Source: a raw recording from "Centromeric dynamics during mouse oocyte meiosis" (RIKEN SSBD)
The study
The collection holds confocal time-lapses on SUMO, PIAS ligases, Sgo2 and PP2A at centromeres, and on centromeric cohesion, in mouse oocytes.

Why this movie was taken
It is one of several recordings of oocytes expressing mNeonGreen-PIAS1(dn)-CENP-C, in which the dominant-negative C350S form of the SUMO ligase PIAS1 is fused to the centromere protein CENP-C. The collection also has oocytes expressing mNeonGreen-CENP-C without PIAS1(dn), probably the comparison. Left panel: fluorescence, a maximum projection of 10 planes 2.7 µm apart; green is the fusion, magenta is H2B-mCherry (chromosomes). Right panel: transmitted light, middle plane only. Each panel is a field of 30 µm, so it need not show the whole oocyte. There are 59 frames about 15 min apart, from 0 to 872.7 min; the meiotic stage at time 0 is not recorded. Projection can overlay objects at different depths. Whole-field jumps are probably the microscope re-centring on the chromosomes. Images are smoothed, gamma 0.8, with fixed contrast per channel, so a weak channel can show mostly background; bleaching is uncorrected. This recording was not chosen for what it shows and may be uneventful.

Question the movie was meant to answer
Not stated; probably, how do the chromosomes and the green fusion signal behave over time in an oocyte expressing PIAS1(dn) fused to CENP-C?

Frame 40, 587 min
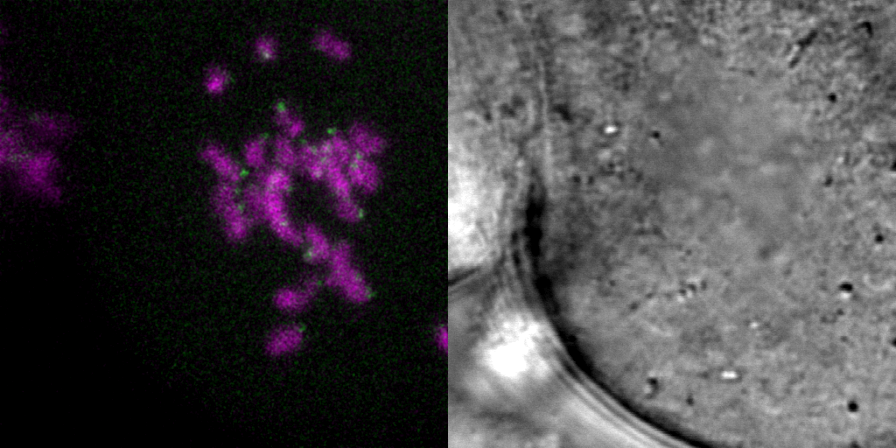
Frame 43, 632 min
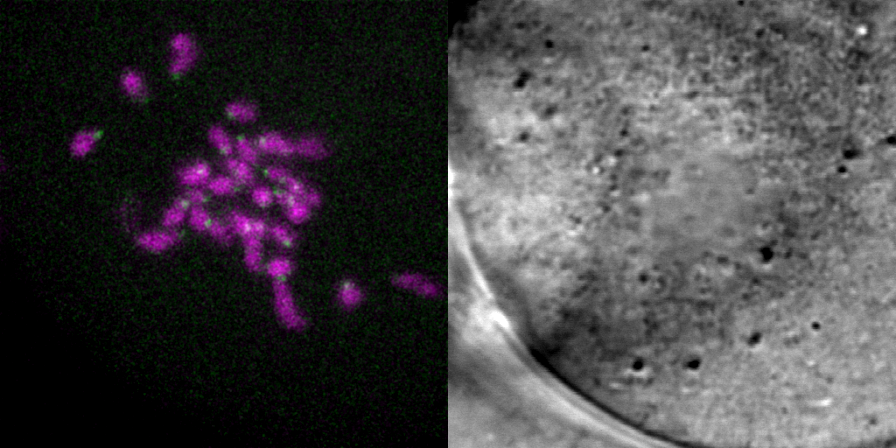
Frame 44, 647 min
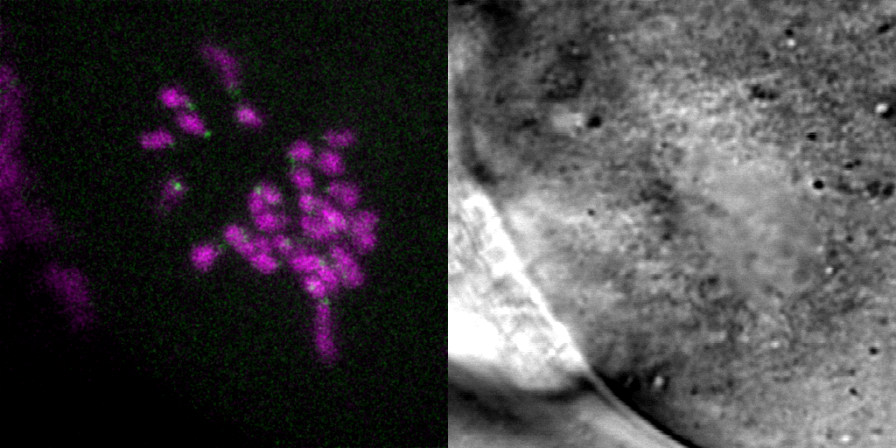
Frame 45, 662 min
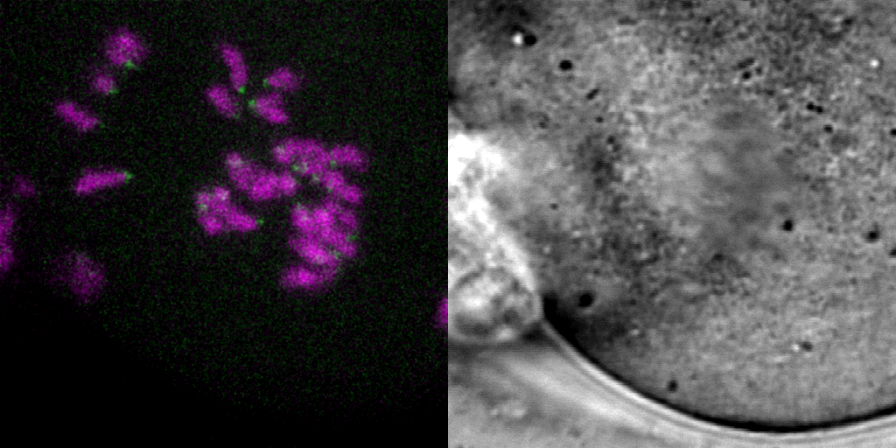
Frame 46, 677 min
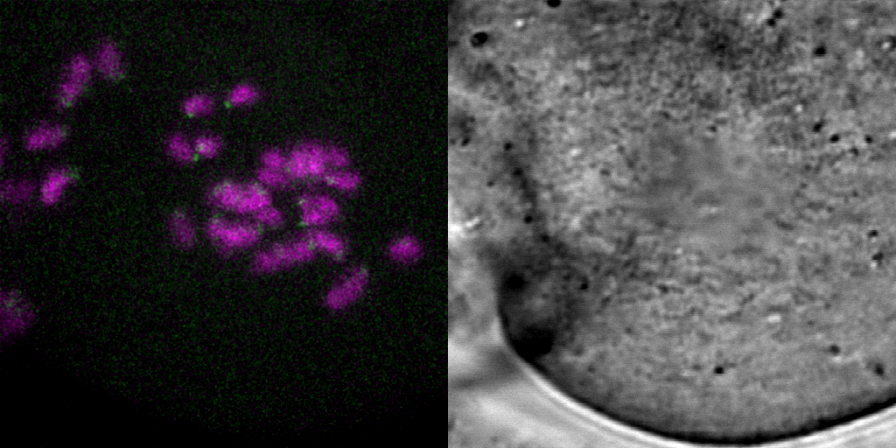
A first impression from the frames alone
More than 20 small, mostly single-focus bodies after anaphase I suggest partial early sister separation. The frames show about 25–30 condensed ovals from 647 min on, many with one PIAS1(dn)–CENP-C focus near one tip and no partner alongside. A balanced meiosis I daughter should hold 20 sister pairs. Homologues separated normally, but no plate held for about 5 h, as expected if many chromatids lack a sister to oppose spindle pull. Inference: centromeric cohesin protection probably failed around anaphase I. The Sgo2–PP2A route and the link to PIAS1(dn) are not shown in this cell. Unequal segregation or mixing of the two chromosome sets could also raise the count.

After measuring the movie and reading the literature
Sister chromatids seem to part after meiosis I
In three of three mouse egg cells carrying a blocking form of PIAS1 at their centromeres, and not in the one comparable control, about 26 to 33 small chromosome bodies appeared after the first division where 20 joined pairs are expected, as if many sisters had come apart early, which is almost certainly what the source study reports.

No test here can show directly that sisters separated: the z-planes are projected and there are no spreads, Rec8 or Sgo2 stainings or active PIAS1-CENP-C control. What follows is counts and sizes in four oocytes.

A mouse oocyte should leave meiosis I with 20 chromosomes, each two sisters joined at the centromere. In L25, expressing dominant-negative PIAS1 fused to CENP-C, the chromosomes part into two sets between 406 and 421 min and one set is extruded. The oocyte's set stays compact until about 497 min, then opens into many small ovals, clear by 542-572 min, which remain scattered until 873 min.

With edge chromatin excluded, the median count is 29 in L25, 26 in L22 and 27.5 in L11, all PIAS1(dn), against 19 in the one CENP-C control that entered meiosis II, L21. So the excess appears in 3 of 3 PIAS1(dn) oocytes and 0 of 1 informative control. Two more controls stayed in meiosis I and say nothing. Isolated bodies are smaller on average, 1.7-2.1 um2 against 2.7, or 0.37-0.46 of each cell's bivalents against 0.50, though frame medians overlap.

The 'single focus' part is weaker than it looks. In L25 56% of isolated bodies show one focus against 16% in the control, but the control's green signal is about twice as clear. With noise added to match, the control shows 47% single; two or more foci are then seen in 53% of control and 27% of L25 bodies, and the difference is smaller for the other two cells. The share also changes with threshold.

Projection could hide or merge bodies and so lower the count; it could also bring polar-body chromatin into view, which affected some frames but not the last. Over-splitting raises counts for large bivalents, but the same methods gave 19 and 23 in the control. Smoothing and bleaching mainly affect foci.

The best reading is early loss of sister cohesion around or after anaphase I. Unequal homologue segregation is less likely, since bodies are small and three cells agree. Cohesin loss, PIAS1(dn) as the cause, and the Sgo2-PP2A route are untested here; whether separation is partial or near-complete is open.

This is almost certainly the intended result. Citing papers identify the source as Ding et al. 2018, whose title states that a post-anaphase SUMO pathway maintains centromeric cohesion; it could not be opened. The nearest paper opened, PMC12436617, repeats that conclusion and obtains single chromatids by another route. Nothing new is established.

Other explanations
(a) Unequal homologue segregation leaving about 30 intact pairs: about 4%. Against: bodies are smaller than the control's in all three cells and it would have to happen in all three. The focus data exclude it less well than first thought, because noise matching removes much of the contrast, and L11's body-size ratio (0.46) is near the control's (0.50).
(b) Polar-body chromatin counted with the oocyte's: about 3% as the main cause. It inflates some L25 frames (edge exclusion moved the median from 32 to 29), but the excess stays, and in frame 59 about 30 bodies form one cluster in the oocyte after the other set was extruded.
(c) Spindle or attachment defect scattering intact pairs: about 3% alone; explains scatter, not number or size. May coexist.
(d) Over-splitting by the segmentation: about 2% as the whole cause. The same counters gave 19 and 23 in the control, though they do over-split large bivalents.
(e) Over-expression or light damage as the cause of the separation, rather than dominant-negative activity: not a rival to what is seen, but cannot be excluded as its cause. CENP-C alone in one oocyte speaks against it only weakly.

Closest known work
Nearest in content: Ding et al. 2018 Curr Biol (no PMC id found; not opened), apparently the same experiment and result.
Nearest that I opened: PMC12436617 (passages). Same: it cites the SUMO/PIAS requirement for pericentromeric cohesin after anaphase I, and itself finds many single sister chromatids after the MI-MII transition. Differs: its cause is uninhibited separase.
PMC8629431 (opened, passages): loss of centromeric REC8 turns bivalents into single chromatids after meiosis I in live mouse oocytes; same appearance, different perturbation.
PMC12618256 (opened, passages): acute REC8 degradation in live oocytes gives scattered single chromatids, up to four by 1.5 h; milder, different cause.
PMC8094117 (opened, passages): cites Ding and suggests, from yeast, that SUMO may modulate PP2A-shugoshin; untested in mouse there.
PMC9194678 (opened, passages): cites Ding on SUMO in the MI-MII transition; no chromatid data matched.
PMC5612927 (abstract only): Mps1-dependent Sgo2 protects cohesin in meiosis I; same class of failure, other pathway.
What is left as new: nothing established.

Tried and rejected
Total foci as a chromatid count: rejected, 43-134 foci per frame shows noise splitting. First isolated-body filter: no control meiosis II bodies, script failed; redone with looser criteria. Raw focus contrast (56% single against 15-16%) as strong evidence: withdrawn after noise matching. Counts including edge chromatin: replaced. Blob counter on MI bivalents: over-splits. Signal-based body number: kept as rough support only, since the control has 4 bodies and overlap in projection loses signal. Controls L1 and L10: never seen in meiosis II, with many black frames. PMC6679583: no match for the searched terms.

